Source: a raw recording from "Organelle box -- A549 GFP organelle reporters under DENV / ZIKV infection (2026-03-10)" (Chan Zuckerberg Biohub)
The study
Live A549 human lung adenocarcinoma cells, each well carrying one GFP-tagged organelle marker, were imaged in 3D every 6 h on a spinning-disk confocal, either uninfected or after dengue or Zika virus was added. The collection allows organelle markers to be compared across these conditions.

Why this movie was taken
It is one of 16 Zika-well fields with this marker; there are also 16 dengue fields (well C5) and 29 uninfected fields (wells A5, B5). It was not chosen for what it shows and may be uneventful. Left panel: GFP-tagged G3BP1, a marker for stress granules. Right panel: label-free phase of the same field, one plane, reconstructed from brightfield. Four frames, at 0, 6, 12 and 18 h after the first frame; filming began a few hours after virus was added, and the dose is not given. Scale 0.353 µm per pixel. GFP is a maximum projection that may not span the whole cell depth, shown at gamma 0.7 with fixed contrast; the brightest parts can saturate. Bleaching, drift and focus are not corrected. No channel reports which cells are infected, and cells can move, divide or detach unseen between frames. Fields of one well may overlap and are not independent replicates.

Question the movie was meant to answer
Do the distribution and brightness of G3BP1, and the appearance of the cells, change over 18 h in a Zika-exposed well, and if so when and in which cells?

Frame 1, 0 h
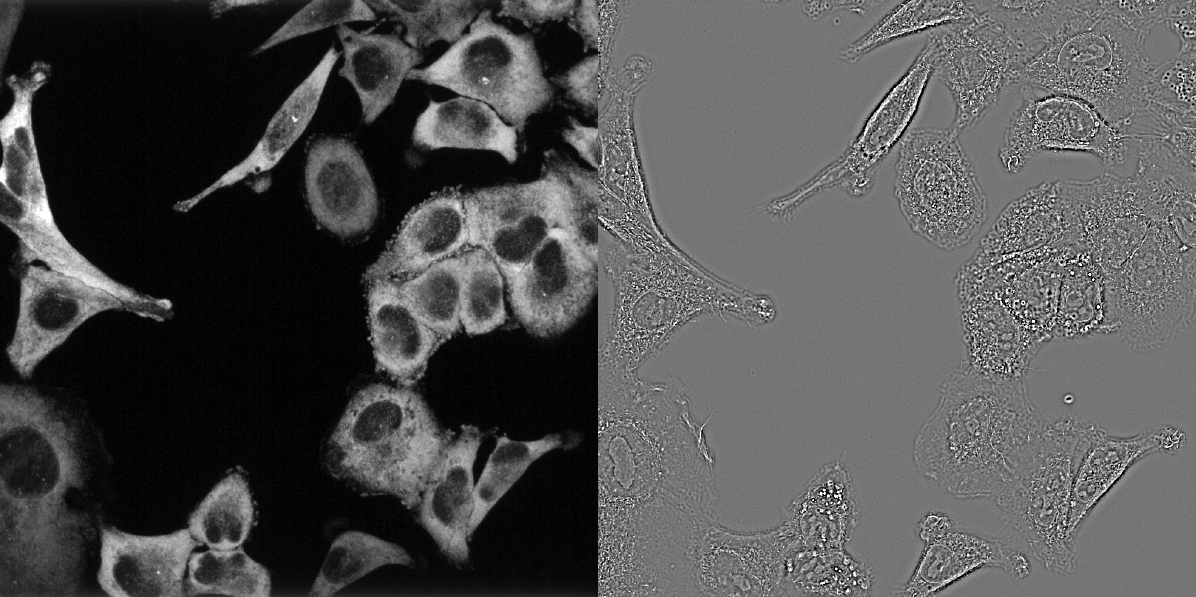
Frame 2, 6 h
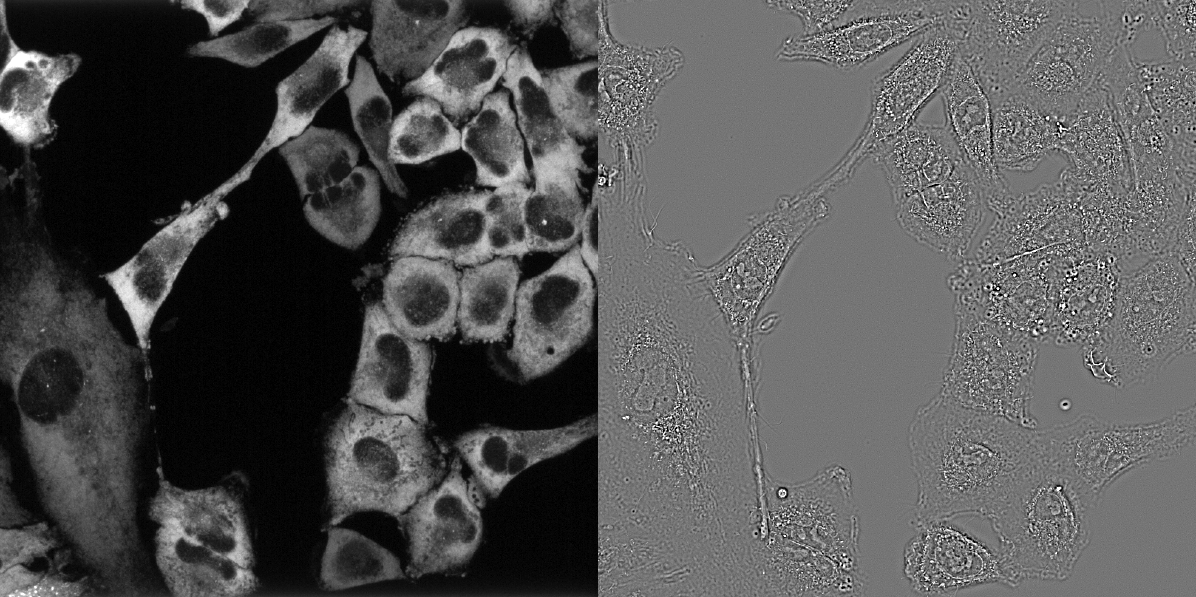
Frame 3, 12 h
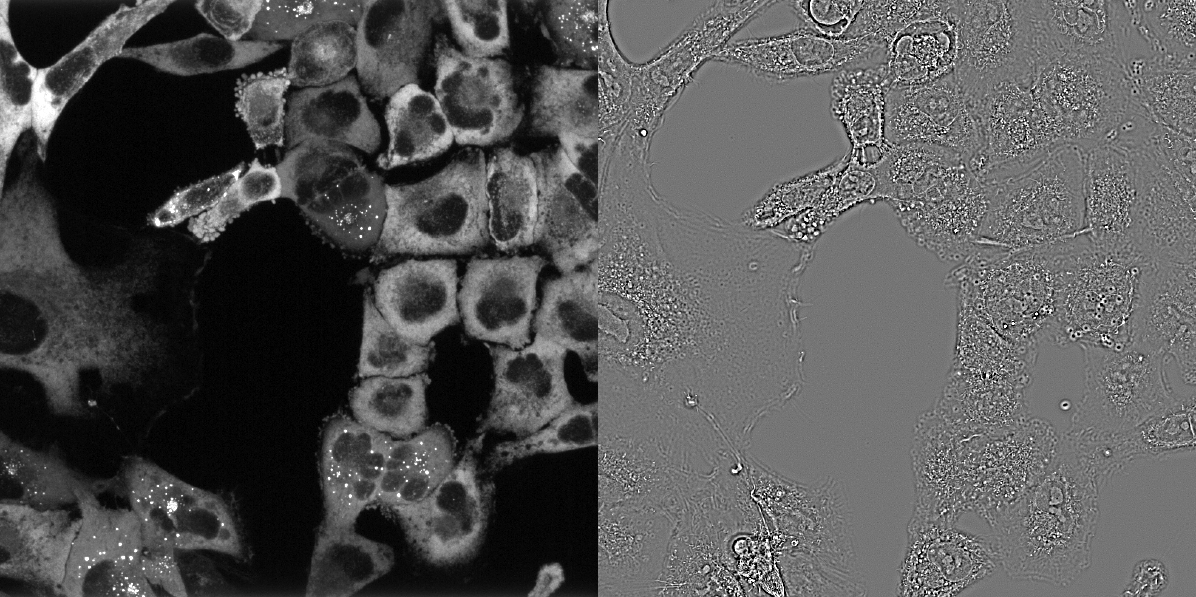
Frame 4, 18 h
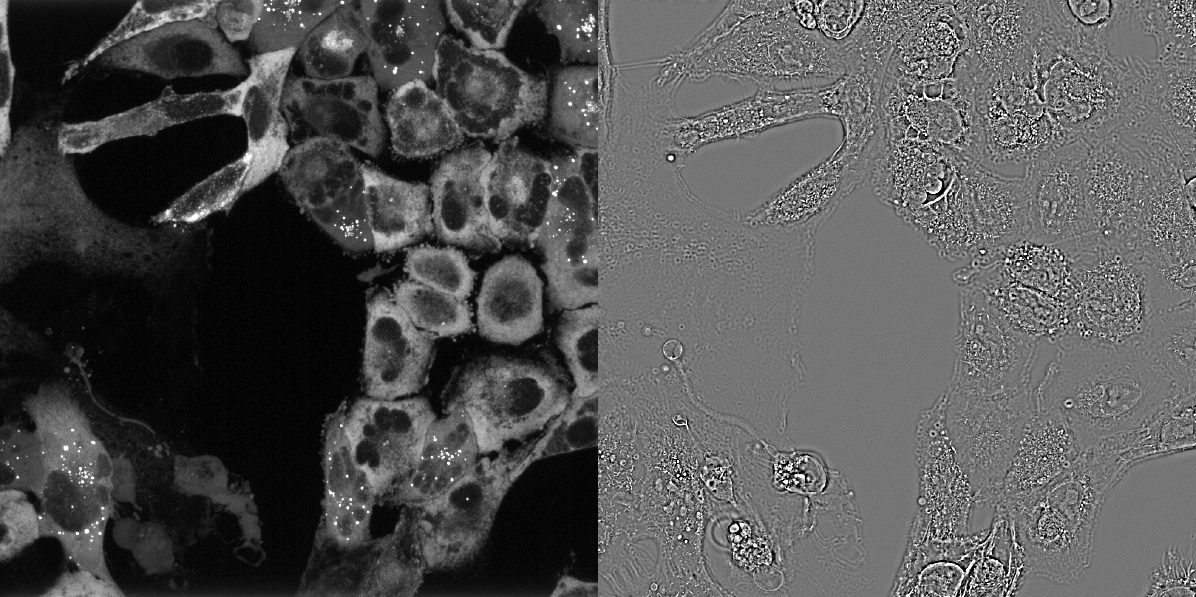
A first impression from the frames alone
Nuclei curve almost into a ring around a broad, mottled G3BP1 zone in cells without scattered granules. At 18 h the dark nuclear profile of one upper island cell wraps nearly all the way round a grainy G3BP1-containing zone, which was fainter at 12 h. These cells hold few or no scattered bright granules. Zika is known to gather ER into a juxtanuclear replication compartment that indents the nucleus, and G3BP1 has been reported at replication sites. My inference is that there may be two alternative G3BP1 states in the well: a juxtanuclear patch with granules suppressed, and scattered granules without a patch. A toroidal nucleus after faulty mitosis, or a thicker rounded cell, could look the same in projection.

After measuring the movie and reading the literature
Dark rings around grainy cell centres after Zika
In a Zika-exposed well a few cells show a dark ring around a grainy central zone by 18 h, but the ring may be part nucleus and part swollen space, the centre usually holds no extra G3BP1, and a count found no sign that such cells avoid stress granules.

First, what failed or could not be done. The proposed exclusion between a central patch and stress granules was tested by count and not supported: 5 of 16 cells with an enclosed mottled core had at least 8 granules, against 13 of 45 other cells (p=1.0). Two automatic shape measures did not separate Zika from uninfected cells. No stain marks infection, DNA, ER or viral RNA, so the cause is untested.

What is seen is a change of cell architecture. The named cell has a lobed dark crescent at 12 h and a near-closed dark ring round a mottled zone at 18 h. Similar cells occur in all three Zika fields opened, all from one well; a broad class comprises 16 of 61 hand-listed cells. In shuffled crops, 5 of 50 Zika and 0 of 38 uninfected were rated strong before decoding, p=0.067; scoring was only partly blind and crops are not independent cells. Plain crescents were, if anything, commoner in uninfected crops (9/38 vs 5/50), so they are ordinary A549 anatomy.

The central zone is not generally rich in G3BP1: core/rim is 0.57 then 0.71 in the named cell, and Zika and uninfected ratios overlap. The left-hand patch does reach 2.0-2.3, but in a rounded, refractile cell where thickness may explain it.

The ring may not be all nucleus. Phase shows a nuclear-looking outline inside its outer edge. Dark area about doubled in a ZIKV_12 cell and rose only modestly in the main cell; the measure depends on radius, failed on a third cell, and also rose in 1 of 7 uninfected controls. Vacuolar or dilated-ER space is thus an inference, about 50%. Maximum projection could place cytoplasm over an indented nucleus and so mimic an enclosed centre; without z this stays open.

The best account is the known one: Zika condenses ER into a juxtanuclear, often toroidal viroplasm that makes the nucleus concave (PMC8699624), with vacuolization also known (PMC7508361). I give the compartment about 55%. Low G3BP1 in the zone agrees with PMC10830107, which saw no enrichment in replication organelles in A549, rather than with PMC6613768 in Huh7.

This is a further example of a known kind. What remains new is small: a live G3BP1-GFP view, and possibly a mixed nuclear and vacuolar ring. The z-stack with DNA, ER and dsRNA stains would decide.

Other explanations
1. Ordinary lobed or horseshoe A549 nuclei round a centrosome/Golgi zone: about 25% for strong rings, and the likely cause of plain crescents. Crescents were 9/38 uninfected vs 5/50 Zika crops, p=0.14, opposite to a Zika effect. Uninfected core/rim 0.68-1.31 overlaps Zika 0.41-2.3, and chosen uninfected cells reach 270-320 deg coverage.
2. Rounding, thickness or overlap in projection: about 15% for rings, about 50% for the bright left patch, whose cell is rounded and refractile. A maximum projection can add cytoplasm lying above or below a nucleus to the apparent centre, so a dished or indented nucleus could look like a ring. It would not easily create a dark annulus, since a dark pixel must be dark in every plane included.
3. Toroidal nucleus from faulty mitosis: about 5%.
4. Saturation, drift, bleaching or display: under 3%; contrast is fixed and the zone unsaturated. Six-hour gaps leave cell identity between frames inferred.
Two alternative G3BP1 states: tested by count and not supported, about 7%. A narrower post hoc subset of full rings without granules exists but was chosen by eye.

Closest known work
Nearest: PMC8699624 (opened). Zika in SNB19 condenses ER into a toroidal viroplasm (mature in 23% of infected cells at 12 h, 79% at 24 h) beside concave, bean-like nuclei. Same geometry and timing; differs in cell line, stains and absence of G3BP1. What is left as new here is only a live A549 G3BP1-GFP view and the possible vacuolar part of the ring.
PMC13517270 (opened): NS3 drives a similar compartment; toroid formation depends on strain.
PMC10754076 (opened): live ER clusters converge perinuclearly in HeLa.
PMC10830107 (opened): RNase L-knockout A549, 24 h Zika: 10% of cells with stress granules, G3BP1 not enriched in replication organelles. Fits mostly unenriched zones.
PMC6613768 (opened): Huh7; G3BP1 localises with replication complexes, about 10% of infected cells with granules. Supports recruitment, unlike most of our ratios.
PMC7508361 (opened): Zika vacuolization in myoblasts; it cites Monel 2017 (PMC5470047), which could not be opened.
PMC7381349 (opened): other organelles, not relevant in the passages read.

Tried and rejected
Automatic concavity/coverage detector: 4-18 hits per ZIKV_13 frame and 5-23 per UN2_8 frame, with gaps between cells included; non-specific. Ray coverage: high in some uninfected cells too. Shuffled crops: the candidate filter missed the conspicuous ZIKV_12 rings at (222,540) and (145,45), so it cannot give prevalence. Long bright phase walls: at 18 h 2, 6, 6 Zika, 5 dengue, 0, 0 uninfected, but at 0 h 4, 4, 2, 5, 2, 2, so not infection-specific. Granule exclusion: no difference, p=0.57-1.0. Dark-area comparison: radius-dependent; two uninfected references merged with neighbours (668, 1531 um2) and were discarded. The remaining four listed movies could not be opened (limit of five); most fields of the archive are unseen.

